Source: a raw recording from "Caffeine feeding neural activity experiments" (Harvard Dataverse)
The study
Five starved, tethered female Drosophila were imaged in 4-min trials before, during and after drinking sucrose alone (one fly), or sucrose with 8 mg/ml (one fly) or 40 mg/ml caffeine (three flies). Controls are pre-feeding trials and the sucrose-only fly; trials of one fly are repeated measures.

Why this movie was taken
It is a post-feeding trial of the 8 mg/ml caffeine + 8 mg/ml sucrose fly, starting 18.8 min after its feeding trial began; no feeding is scheduled in it. All neurons express GCaMP6f (calcium) and tdTomato (anatomy). Top left: two-photon cross-section of the cervical connective, GCaMP6f green, tdTomato magenta, not motion-corrected; axons appear as ellipses, paired giant fibres at the dorsal midline, dorsal up (inferred), 0.48 µm/px across. Top right: motion-corrected GCaMP dF/F (black 0 or less, blue 40%, red 100%, orange 200%, yellow 300%, white 400% or more); F0 comes from this trial's dim frames, and residual motion can mimic signal, mainly at edges. Bottom: synchronised side view on an air-supported ball, head right. 243 frames, 0.986 s each (0-239.5 s), averaging 16 scans; the 80 fps video is averaged likewise, so steps are not resolved.

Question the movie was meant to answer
Does calcium activity in the connective change during this trial, where and when, and how does it relate to the fly's visible behaviour?

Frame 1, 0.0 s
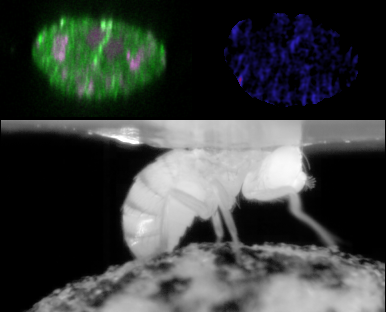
The cervical connective is the fly's neck cable, carrying descending axons from brain to ventral nerve cord, where leg, wing and abdominal motor circuits lie, and ascending axons that report body state and movement back to the brain. When an axon fires, calcium enters through voltage-gated channels and GCaMP6f brightens, with a decay slow enough that each one-second frame sums many spikes; tdTomato marks anatomy regardless of activity. The two large, GCaMP-poor profiles flanking the dorsal midline are probably the giant fibres, which drive escape. Caffeine has several targets, among them adenosine receptors, phosphodiesterases and ryanodine-receptor calcium stores; in flies its wake-promoting effect needs dopamine but not the one known adenosine receptor (PMC4751479), so ingested drug could alter arousal or neuronal calcium by more than one route. This trial asks whether that happens in one fly, about 19 minutes after feeding began.

At the start the axon population sits near baseline: dF/F is low and patchy, and the single high speck on the lateral rim could be residual motion. The fly stands with legs on the ball, a foreleg reaching ahead with a slightly blurred tip, so some limb movement is likely. Her rounded, downcurled abdomen touches the ball; it is probably distended by the meal, though eggs could contribute.

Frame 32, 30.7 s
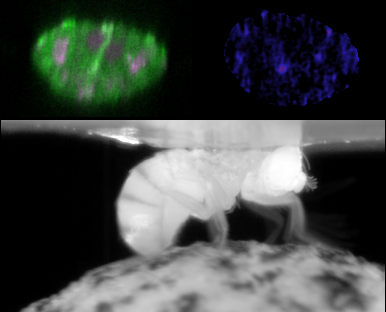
The fly has left near-stillness for repeated bouts of leg movement, and calcium rises with them in a few axon groups rather than across the whole connective. Within 2 s her legs and the ball blur together, so she is driving the ball, probably by walking; by 30.7 s the ball is slowing while the forelegs still move.

A small cluster at the ventral end of the midline axon streak reaches about 100% at 2.0 s and again at 17.8 s and between 21.8 and 26.7 s, and is fading at 30.7 s. From 8.9 to 13.9 s, however, it stays nearly silent although the ball never stops, and it is quiet again at 20.8 s. It therefore does not simply follow ball motion. In both gaps the proboscis shows as a rounded knob below the head and the forelegs reach down rather than folding beneath it, so the cluster may need a particular leg pattern. A bundle on the dorsolateral rim, with a weaker counterpart on the other side, rises from 7.9 s to about 170% and is gone by 12.9 s while the proboscis is still out. Raw GCaMP brightens there too, favouring real firing, although rim motion could contribute. It is quiet at 20.8 s, so a proboscis link is only a guess.

The giant fibres stay dark, and no connective-wide calcium wave appears. Nothing here isolates a caffeine effect.

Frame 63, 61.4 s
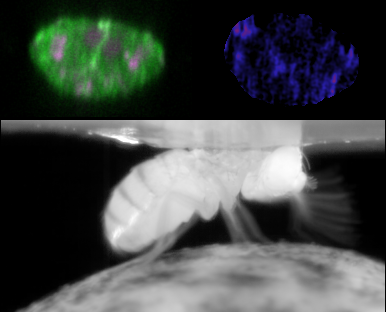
The fly alternates between driving the ball and pausing, and part of her connective follows that switch. At 40.6 and 51.5 s legs and ball are nearly still, the proboscis is clearly extended, and dF/F falls close to baseline almost everywhere. At 35.6, 45.5 and 56.4 s she is probably walking and calcium rises again, including about 80-120% in the ventral-midline cluster. These axons may carry walking commands or leg feedback; calcium alone cannot say which.

By 61.4 s the midline cluster is weak although the ball still moves and the forelegs sweep in front of her head, so her type of leg action may matter. Two lateral groups, one beside the dorsolateral bundle and one ventrolateral on the opposite side, were strong at 56.4 s and remain moderately raised; both lie near the rim, where motion could contribute.

The dorsolateral bundle itself is quiet in both extensions, weakening the earlier proboscis guess. Flies often extend the proboscis spontaneously while resting (PMC10076225), so this does not indicate a caffeine effect. The giant fibres stay dark.

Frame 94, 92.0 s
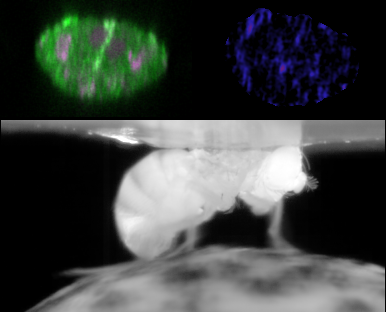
The fly's connective switches on and off with locomotion, and its clearest signal is in the ventral-midline cluster. At 66.3 and 87.1 s her legs and the ball blur and these axons exceed 100%; inside another bout, at 77.2 s, they dip to about 70%. When only a foreleg tip waves over a nearly still ball, the cluster fades (71.3 s) and then falls silent (72.2-73.2 s), and at 82.1 s, with slight foreleg movement left, almost the whole connective is near baseline. The midline end brightens in raw GCaMP too, so real firing is likely.

Driving stops from 89 to 91 s, and at 92.0 s a new bout is starting with the proboscis out; the cluster is only half raised, so it may lag the onset or need a different leg pattern. Her abdomen curls under in most of these bouts, but at 70.3 s it is stretched rearward while the cluster stays near 85%, so posture alone is a poor explanation.

The dorsolateral bundle and its counterpart rise to roughly 50% at 73.2 s, while she stands. The edge spot beside it, at 300% or more at 87.1 s, has no matching rise in raw GCaMP, so it is probably residual motion. The giant fibres stay dark. Repeated recovery argues against runaway calcium, but within-trial F0 would hide a steady caffeine-induced rise.

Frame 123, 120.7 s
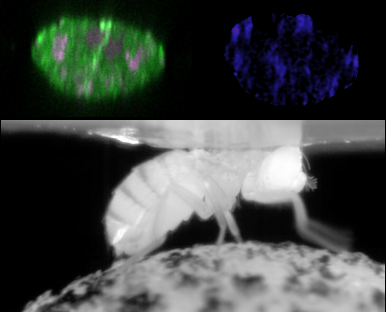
The fly splits foreleg waving from whole-body driving, and her axons distinguish them only partly. At 97.0 s a wide foreleg sweep in front of her head, with the ball still moving, accompanies the broadest rise of this interval: groups near both lateral margins reach about 100% and a more ventral group near the midline about 60%, while the dorsolateral bundle stays quiet. Smaller foreleg waves at 106.9, 110.8 and 120.7 s, the last two over a nearly still ball, leave the connective mostly below 50%. Sweep vigour or overall effort may therefore recruit the lateral axons, though rim motion could exaggerate them.

The ventral-midline cluster is near 80-100% in the bouts of 93-96 and 101.9-105.9 s. At 113.8-114.8 s the ball blurs with the proboscis out and the abdomen curling, yet the cluster is silent; it is half raised at 115.8 s and near 90% at 116.8 s. Driving and curling are thus insufficient, and either a lag behind onset or a particular leg pattern would fit. The dorsolateral bundle rises at 111.8-112.8 s, while she stands, and reaches about 115% at 115.8 s, brightening in raw GCaMP both times, so it does not need driving.

The modest dorsal-midline patch at 120.7 s could be edge motion. The giant fibres remain dark, and calcium again settles.

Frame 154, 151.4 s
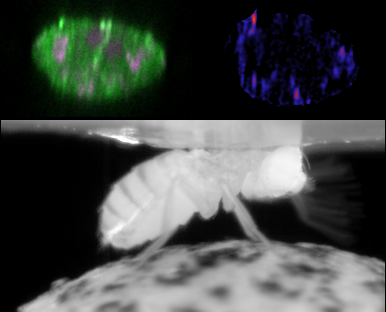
The fly again separates driving the ball from waving a foreleg, and the ventral-midline axons favour driving. At 124.7-125.7 s, with legs, ball and curled abdomen all blurred, this cluster exceeds 100% and its raw GCaMP brightens. At 135.6 s, with the abdomen swung up rearward, it does so again, then eases to about 75% at 136.6 s; curling is therefore not required. At 133.6 s, one second before that rise, the ball already moves with the proboscis out and the cluster is nearly silent. Another bout at 142.5-145.5 s takes it past 100%. It fades or is quiet during foreleg waving over a nearly still ball at 130.6, 146.5 and 151.4 s.

At 141.5 s her proboscis extends and most of the connective nears baseline, but the dorsolateral bundle reaches about 90% and brightens in raw GCaMP. It was already raised at 138.6 s, while she stood waving a foreleg and before the proboscis was clearly visible, so proboscis movement is not its only possible trigger; head or foreleg control, or preparation for the coming bout, could share these axons. It is quiet at 146.5 s and again at 151.4 s, during a wide foreleg sweep. The bright edge beside it at 151.4 s, and the ventral and lateral rim spots, are doubtful because the corrected outline is distorted. The giant fibres stay dark.

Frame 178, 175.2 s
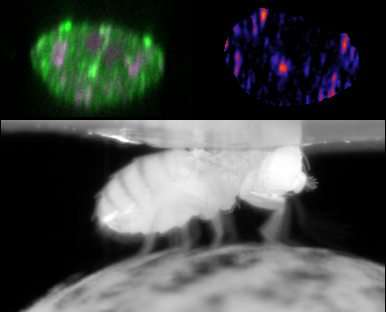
The fly passes from foreleg waving through deep stillness into vigorous driving, separating two axon groups that earlier bouts often mixed. Waving stops by about 158 s, and from then to 169 s legs and ball are still and almost the whole connective is near baseline, although the shape below her head changes from frame to frame, so the proboscis is probably extending repeatedly. At 170.2 s, while she is still stationary, the dorsolateral bundle begins to rise; by 172.2 s it is near 180% and its counterpart on the other side near 100%. Both brighten in raw GCaMP, and stillness makes motion an unlikely cause. These axons therefore do not need walking. The proboscis is out then too, but similar extensions in the preceding 12 s came with at most a small brief rise, so extension alone does not drive them. Preparation to move is plausible, since the legs start to move at 172-173 s and clear driving follows at 174.2 s.

The ventral-midline cluster stays silent until driving begins, then reaches about 145% at 174.2-175.2 s as legs and ball blur and her abdomen lifts rearward. This supports its driving association and shows that a curled abdomen is unnecessary even for a strong response. Lateral groups join, though rim motion may contribute. The giant fibres stay dark.

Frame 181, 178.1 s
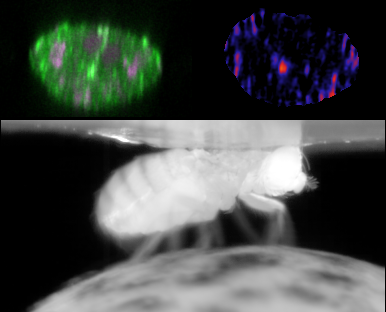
The fly briefly stops driving the ball and then restarts, and the ventral-midline axons follow each switch within about a second. At 176.2 s the ball is sharp and only a foreleg tip sweeps; the cluster drops from about 145% to about 40%. By 177.2 s almost the whole connective is at baseline, although the forelegs and another leg still move. When legs and ball blur together at 178.1 s, the cluster returns to about 150% and brightens again in raw GCaMP. This stepwise fall fits firing that stops with the bout, followed by calcium clearance and GCaMP6f decay. Locomotor command or leg-load feedback could both explain it, since onset order is unresolved.

The lateral groups return too, but the dorsolateral bundle, about 170% at 175.2 s, does not fully recover, so it is not tied to driving. It is also quiet at 177.2 s, when a rounded, possibly proboscis shape hangs below the head, further weakening that link. The giant fibres stay dark.

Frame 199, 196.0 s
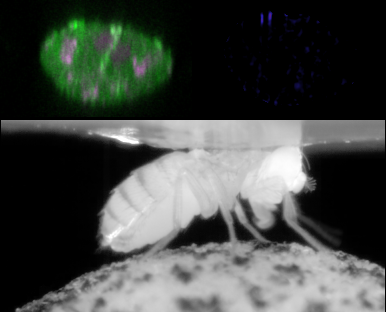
The fly stops driving and spends the interval waving a foreleg from a planted stance, and her axons quieten in sequence. At 181.1 s the ball is slowing and the ventral-midline cluster has eased to about 90%, while lateral groups on both sides reach about 150%. By 183.1 s that cluster is silent, the lateral groups are falling, and the dorsolateral bundle and its opposite counterpart have risen with bright raw GCaMP; at 184.1 s they stand near 170% and 115%. They stay raised to 189.0 s and fade by 190.0 s although waving is vigorous, so foreleg movement alone does not sustain them. No proboscis is visible meanwhile.

A different, more ventral axon group near the midline begins to rise at 190-191 s. It peaks near 145% at 192.0 s, is still high at 194.0 s and has gone by 196.0 s. It lies inside the rim and brightens in raw GCaMP, favouring real firing. The proboscis is fully out by 191.0 s and remains out at 196.0 s, so held extension does not sustain the response. A foreleg is sweeping high in front of her head over the same seconds, and lateral groups jump to about 110-130% at 192.0 s, so the group may signal foreleg or postural control as readily as proboscis movement. The giant fibres stay dark.

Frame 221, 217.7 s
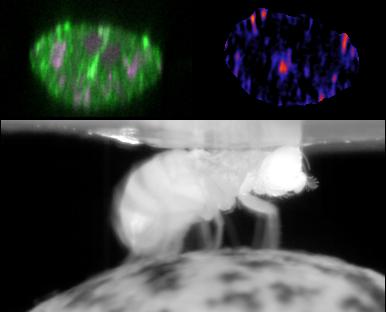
The fly drives the ball in three bouts separated by planted stances, and her ventral-midline axons respond in each while staying quiet between them. At 199.9 s her abdomen is raised rearward, and at 217.7 s it is tightly curled under; both times legs and ball blur, the cluster exceeds 100% and its raw GCaMP brightens. Similar responses in opposite abdominal postures favour a signal tied to locomotor drive or leg feedback over one reporting abdominal position. A brief bout at 204.9-205.9 s, with the forelegs also sweeping ahead of her, raises the cluster only to about 60% and the lateral groups to about 100%. At 214.8 s the ball begins to move while the cluster is still silent, and it rises a second later.

From 206.8 to 213.8 s she waves a foreleg over a still ball, and most of the connective stays near baseline, even as her abdomen tip extends at 213.8 s. A proboscis-like shape at 206.8 s comes without the more ventral response seen at 192-194 s, so that link remains unconfirmed, although a brief response at extension could have been missed.

The dorsolateral bundle and its counterpart reach about 130% at 217.7 s, but the profiles are sheared then, so rim motion may exaggerate them. The giant fibres stay dark.

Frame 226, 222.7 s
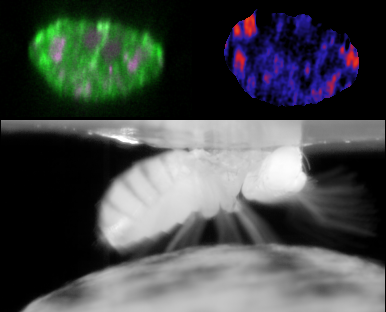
The fly shifts from walking-like driving to a mixed, probably more strenuous action, and activity in her connective moves from the midline toward the sides. From 217.7 to 220.7 s, with the abdomen curled and then beginning to unfold, the ventral-midline cluster stays above 100%. By 221.7 s the abdomen is stretched rearward, a foreleg sweeps widely before her head and the ball blurs about as strongly as before, yet the cluster falls to half, and its raw GCaMP dims by 222.7 s. Ball motion alone therefore does not set this signal, and my link to locomotor drive needs narrowing: particular leg coordination or foreleg loading may matter more. Rearward extension alone is a poor explanation, since the cluster was strong in that posture at 175.2 s.

Lateral groups on both sides climb past 100%, over a weak rise across much of the connective that includes the more ventral group near the midline, recalling the foreleg sweep at 97.0 s. The dorsolateral bundle itself stays quiet, so it is a separate population. Effort or arousal could recruit the lateral axons, though tissue shift may contribute. The giant fibres stay dark.

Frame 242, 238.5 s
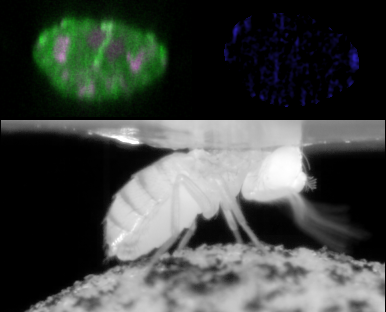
The fly alternates planted foreleg waving with driving, and her ventral-midline axons fire mainly in the driving. The lateral groups on both sides peak near 170% at 223.7 s and decay over the next few seconds, outlasting the midline cluster. At 225.6 and 230.6 s the ball is still while a foreleg waves, and most of the connective is near baseline. At 227.6 s driving resumes and the cluster is only a third raised, but by 228.6 s it reaches about 80%, a lag of about a second like that at several earlier onsets. At 233.6 and 235.5 s legs and ball blur, the forelegs work beneath her head, and this cluster reaches about 100% with brighter raw GCaMP. Together with its weakness during the high foreleg sweep at 222.7 s, this favours foreleg stepping or loading over ball speed.

Lateral groups rise again by 235.5 s, but the sharpest dorsolateral peak sits at the motion-prone rim. By 238.5 s she is planted and waving, and calcium has cleared almost everywhere. The trial thus shows recurrent, movement-linked activity with recovery and no visible giant-fibre response. Attributing any of it to caffeine would require her pre-feeding trials and the sucrose control.

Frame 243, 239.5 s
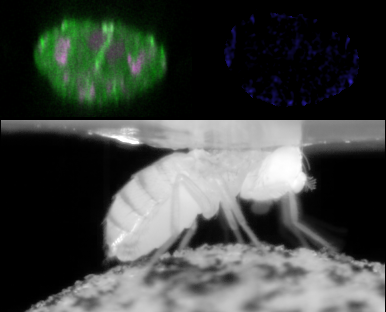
The fly ends her foreleg waving by setting at least one foreleg down toward the ball, and almost no axons in the connective are detectably recruited. The foreleg that was a broad blur at 238.5 s is now mostly sharp, its tip near the surface with only a faint trace of the sweep, while the ball stays still and dF/F remains near baseline. The ventral-midline cluster is silent, so placing a foreleg is not enough to activate it. This weakens simple foreleg contact as its trigger, and leaves active stepping or load during driving as better candidates, although a late contact might not yet have raised GCaMP6f.

A pale, rounded, proboscis-like shape hangs below her head without the more ventral response seen at 193.0 s or a dorsolateral one, so neither proboscis link is supported. The giant fibres stay dark. The trial closes with calcium low, showing recovery after driving but no evidence specific to caffeine.

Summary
The cervical connective carries descending commands from brain to nerve cord and ascending reports of body state. Firing admits calcium, which GCaMP6f reports as a sum over about a second. This fly, 19 minutes after feeding began, alternated driving the ball, waving a foreleg from a planted stance, and resting, sometimes with the proboscis extended. Driving filled nearly two-thirds of the first two minutes but under a third of the last two, with the longest rest at 158-172 s. Selected axon groups followed these switches; the whole connective did not. A ventral-midline cluster rose to about 100-150% in most driving bouts (66.3, 87.1, 125.7, 174.2, 217.7 s), fell within about a second of a stop (176.2-177.2 s), and returned on restarting (178.1 s). It was weak during foreleg waving (73.2, 146.5, 184.1 s) and in some driving (8.9-13.9, 113.8-114.8, 222.7 s). A dorsolateral bundle with a counterpart on the other side rose mostly outside driving (112.8, 141.5, 171.2, 184.1 s), while separate lateral groups rose with driving and wide foreleg sweeps (97.0, 181.1, 223.7 s). Calcium repeatedly returned near baseline (82.1, 163.3-167.3, 239.5 s), and the giant fibres stayed dark throughout.

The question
The movie answers partly. Calcium clearly changes, and where and when are best shown by the ventral-midline cluster: it lies inside the motion-prone rim, brightens in raw GCaMP, and exceeds 50% in about three-quarters of driving frames but in none with the ball still. The relation to behaviour is real but imperfect, since the cluster is nearly silent in some driving. Dorsolateral bundle activity is best supported at 170-173 s, when the fly was still; an edge spot beside it (87.1 s) is probably motion. One-second averaging hides steps and onset order, so command and feedback cannot be separated. The sucrose-only fly also shows calcium rising in movement bouts and settling at rest, both before feeding and 24 minutes after, so movement-linked activity as such needs no caffeine. No connective-wide wave appeared, but within-trial F0 would hide a steady rise, and a drug effect would need this fly's pre-feeding trials.

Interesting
1. The ventral-midline axons distinguish kinds of leg action. They rise with the abdomen curled (217.7 s) or raised (175.2 s), yet fade during a high foreleg sweep while the ball still moves (221.7-222.7 s). In 12 of the 13 driving frames where they stay below 25%, the proboscis is out and the forelegs reach down rather than folding, often in the first second or two of a bout. They may carry a stepping command or foreleg-load feedback. Confidence is moderate for the association, low for its cause. Regressing dF/F on 80 fps leg, proboscis and ball tracking, then imaging or silencing genetically identified axons, would test this.

2. The dorsolateral bundle becomes active on both sides in a stationary fly (170.2 s), about four seconds before clear driving, and earlier stationary rises (111.8, 138.6 s) also preceded bouts. Yet 182-189 s led to no bout for about ten seconds, and many bouts had no such prelude. It could signal preparation, arousal, or head or proboscis control. I am fairly confident of the activity, unsure of its role. Aligning every event to movement onset, with head and proboscis tracking, would help.

3. A more ventral group near the midline peaked near 145% at 192.0 s, just after the proboscis extended, then settled while it stayed out (196.0 s). It rose weakly in wide foreleg sweeps (97.0, 222.7 s) and not during the long run of extensions at 158-170 s. Foreleg control is therefore as likely as proboscis movement; confidence is low. Evoked extensions without leg movement would test it. Ascending neurons that integrate proboscis extensions are known (PMC10076225), but they ramp up over a train, unlike this group.

